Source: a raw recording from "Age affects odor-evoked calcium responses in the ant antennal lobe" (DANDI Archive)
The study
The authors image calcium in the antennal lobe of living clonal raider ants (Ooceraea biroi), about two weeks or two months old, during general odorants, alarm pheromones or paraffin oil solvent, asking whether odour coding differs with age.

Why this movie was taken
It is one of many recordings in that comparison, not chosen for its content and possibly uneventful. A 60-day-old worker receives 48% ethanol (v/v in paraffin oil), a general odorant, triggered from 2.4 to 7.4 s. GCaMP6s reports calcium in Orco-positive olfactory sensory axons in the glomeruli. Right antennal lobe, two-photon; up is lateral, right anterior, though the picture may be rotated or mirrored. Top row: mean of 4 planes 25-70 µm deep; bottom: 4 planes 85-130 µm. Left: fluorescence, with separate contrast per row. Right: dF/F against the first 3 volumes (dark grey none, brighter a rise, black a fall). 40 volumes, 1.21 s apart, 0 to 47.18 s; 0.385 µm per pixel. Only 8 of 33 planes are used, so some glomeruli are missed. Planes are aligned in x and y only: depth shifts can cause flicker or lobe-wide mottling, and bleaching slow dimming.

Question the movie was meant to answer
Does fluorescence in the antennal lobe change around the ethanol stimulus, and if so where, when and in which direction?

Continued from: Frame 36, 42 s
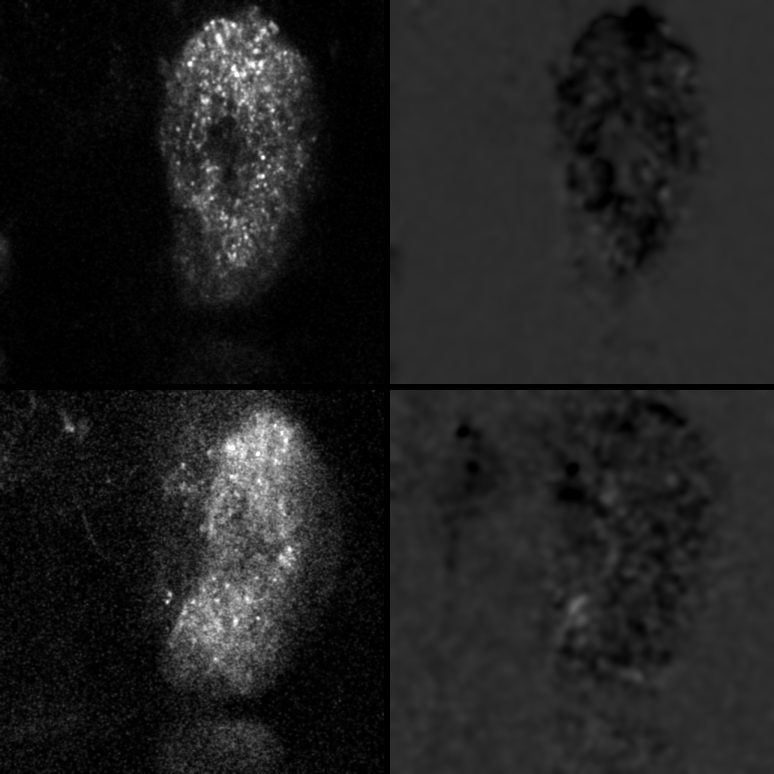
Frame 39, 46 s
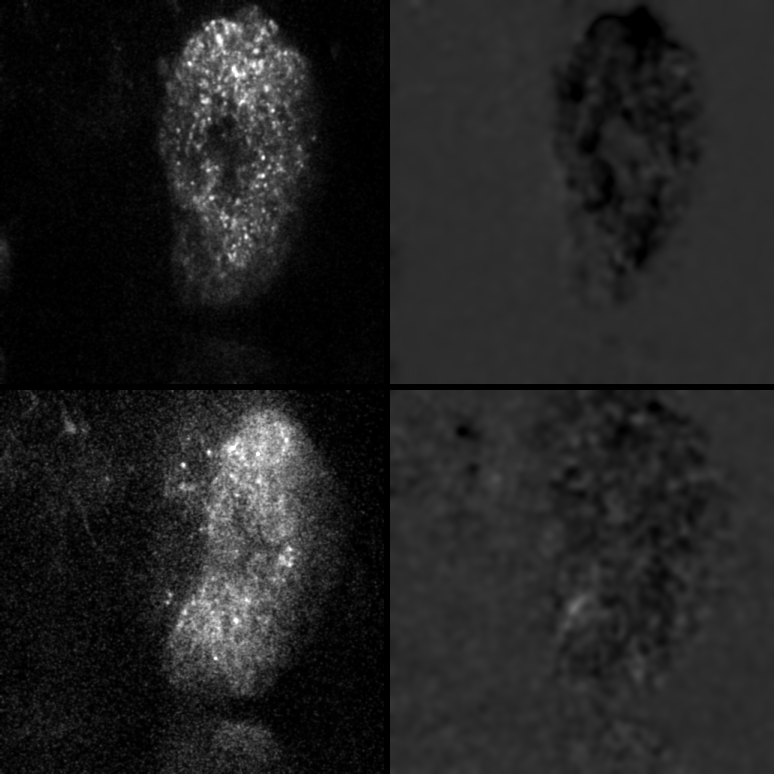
The axons show no ethanol-linked change 36 to 39 s after the trigger ended, and the deep tissue probably makes another quick depth movement. The deep posterior-lateral dark spots join at 44 s, spread into a branched patch at 45 s and vanish by 46 s, just as bright varicosities or short processes reappear there. GCaMP6s loss that reverses as its structures return is displacement, not inhibition or bleaching.

The deep posterior-medial rise survives this change, now clear for about 13 s, so slow spontaneous calcium in a few axons is not excluded. Yet it goes from a blob at 44 s to an oblique streak, with a faint tail along the margin again at 46 s, and its axon pattern still differs from the baseline, so shifted structures remain likelier.

Superficial falls around the core and lateral rim hold steady, the whole neuropil staying about 13% below baseline. Across the recording, the best ethanol-timed signal remains the weak superficial lateral-posterior rise of about 5 to 11 s, strengthened because ethanol also raised GCaMP6s in that quarter in this ant's other trial and in two other ants.

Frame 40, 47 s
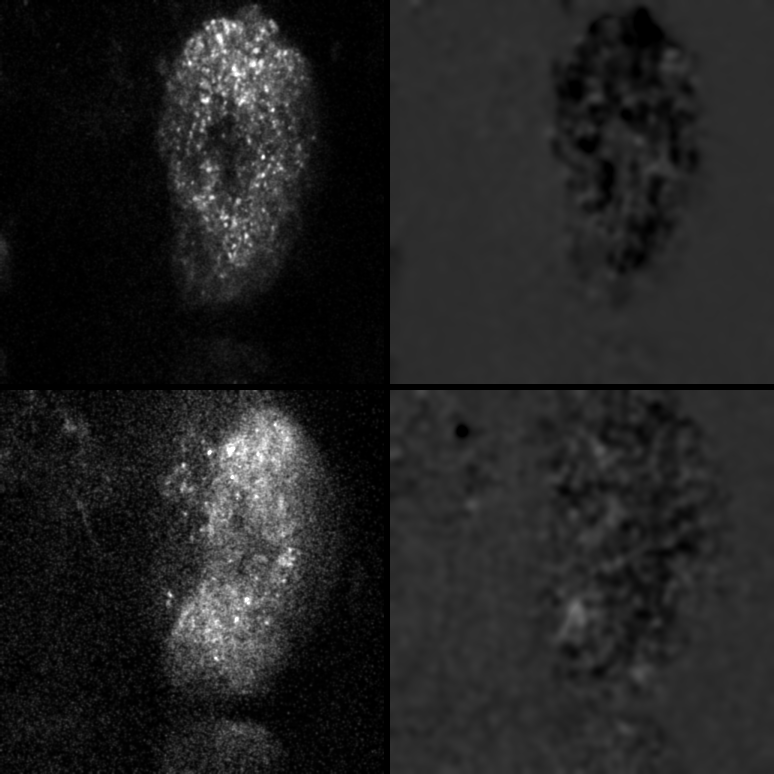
The recording ends with no new glomerulus-shaped calcium response in the sensory axons, about 40 s after the trigger ended, while the tissue probably keeps shifting. Outside the deep lobe, the bright process on the posterior-lateral side dims and its GCaMP6s fall sharpens into a round spot, while a rounded structure beyond the medial end shows a broader outline. Different structures in view suggest a depth change rather than altered firing.

The deep posterior-medial rise, now clear for about 14 s, stays in place at about 24% but turns from an oblique streak into a wedge. Displaced tissue is the likelier cause, slow spontaneous calcium in a few axons a possible one; its late start argues against ethanol. Superficial falls around the core become blotchier, with faint rises on the anterior side, as displacement plus bleaching could leave them.

Overall, this trial offers one weak but plausible ethanol response, the superficial lateral-posterior rise of about 5 to 11 s. In another ethanol trial, this same ant's axons responded clearly in two superficial glomeruli that stay near or below baseline here. The weak signal therefore need not mean that the old worker fails to detect ethanol: delivery, adaptation or imaged depth may differ between trials.

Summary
Odour opens Orco-containing receptor channels on antennal sensory neurons. Their axons carry the resulting firing into antennal-lobe glomeruli, where GCaMP6s reports calcium entering the terminals: the lobe's input, not its output.

At 0 s, resting indicator already outlined the axon-filled neuropil. During the ethanol trigger (2.4 to 7.4 s) most of it showed only fine mottling. One compact rise appeared in superficial lateral-posterior axons at about 5 s, peaked near 11% at 7 s and fell to about 4% by 12 s. A deep posterior-medial rise of up to about 9% was present from 4 s and gone by 15 s; a deep anterior one lasted from 8 to about 16 s.

Scattered falls then deepened. At 23 s varicosities abruptly changed at both depths and largely returned in the superficial planes by 25 s, indicating brain movement. A lateral crescent of falls followed at 27 to 30 s, probably from further displacement. The deep posterior-medial spot rose again faintly from 29 s and clearly from 33 s, lasting, with changing shape, to 47 s. Superficial axons ended about 13% below baseline, probably through bleaching plus displacement.

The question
Yes, weakly. Superficial lateral-posterior fluorescence rises from about 5 s, peaks near 11% at 7 s and decays to about 4% by 12 s. The timing fits ethanol, and the patch brightens while its varicosities largely keep their arrangement. In this ant's other ethanol trial the same spot rose about 6%, and there and in two other ants stronger ethanol rises appeared in the same quarter of the lobe. Confidence is moderate, because the rise is small and movement could add to it. The deep posterior-medial rise also has odour timing, but this ant's other ethanol trial lacks it; the deep anterior one changed shape beside bright puncta.

Falls are widespread at 12, 24, 36 and 47 s, but structures shift with them and bleaching is likely, so they do not demonstrate inhibition. Two superficial glomeruli that gained about 27 and 45% in this ant's other ethanol trial stayed near or below baseline here. This trial therefore cannot show that the worker fails to detect ethanol; delivery, adaptation or imaged depth may differ between trials.

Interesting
1. The deep posterior-medial spot rises twice: at 4 to 11 s with its axon pattern little changed, and clearly from 33 s (36 and 47 s) with a different pattern. The first could be odour-evoked or spontaneous calcium; the second is more likely varicosities shifting into focus. Confidence in activity is low for both. Recording without odour, with all planes aligned in depth and a calcium-insensitive red reference, would separate these.

2. The superficial core holds few labelled axons throughout. It may contain projection-neuron and interneuron neurites, with sensory terminals mainly around it. The sparse labelling is clear; its identity is a guess. Synaptic, projection-neuron and glial staining of the same lobe could test it.

3. A fine process lies posterior to the deep lobe, and parts of it come in and out of view (12, 36 and 47 s). In this ant's other ethanol trial it runs unbroken from a bright body to the lobe's posterior-medial edge. It could be the neurite of a labelled cell, a stray Orco-positive axon or an autofluorescent trachea. Confidence in its identity is low. Tracing it through the full stack, with antibody staining and unlabelled controls, would help.

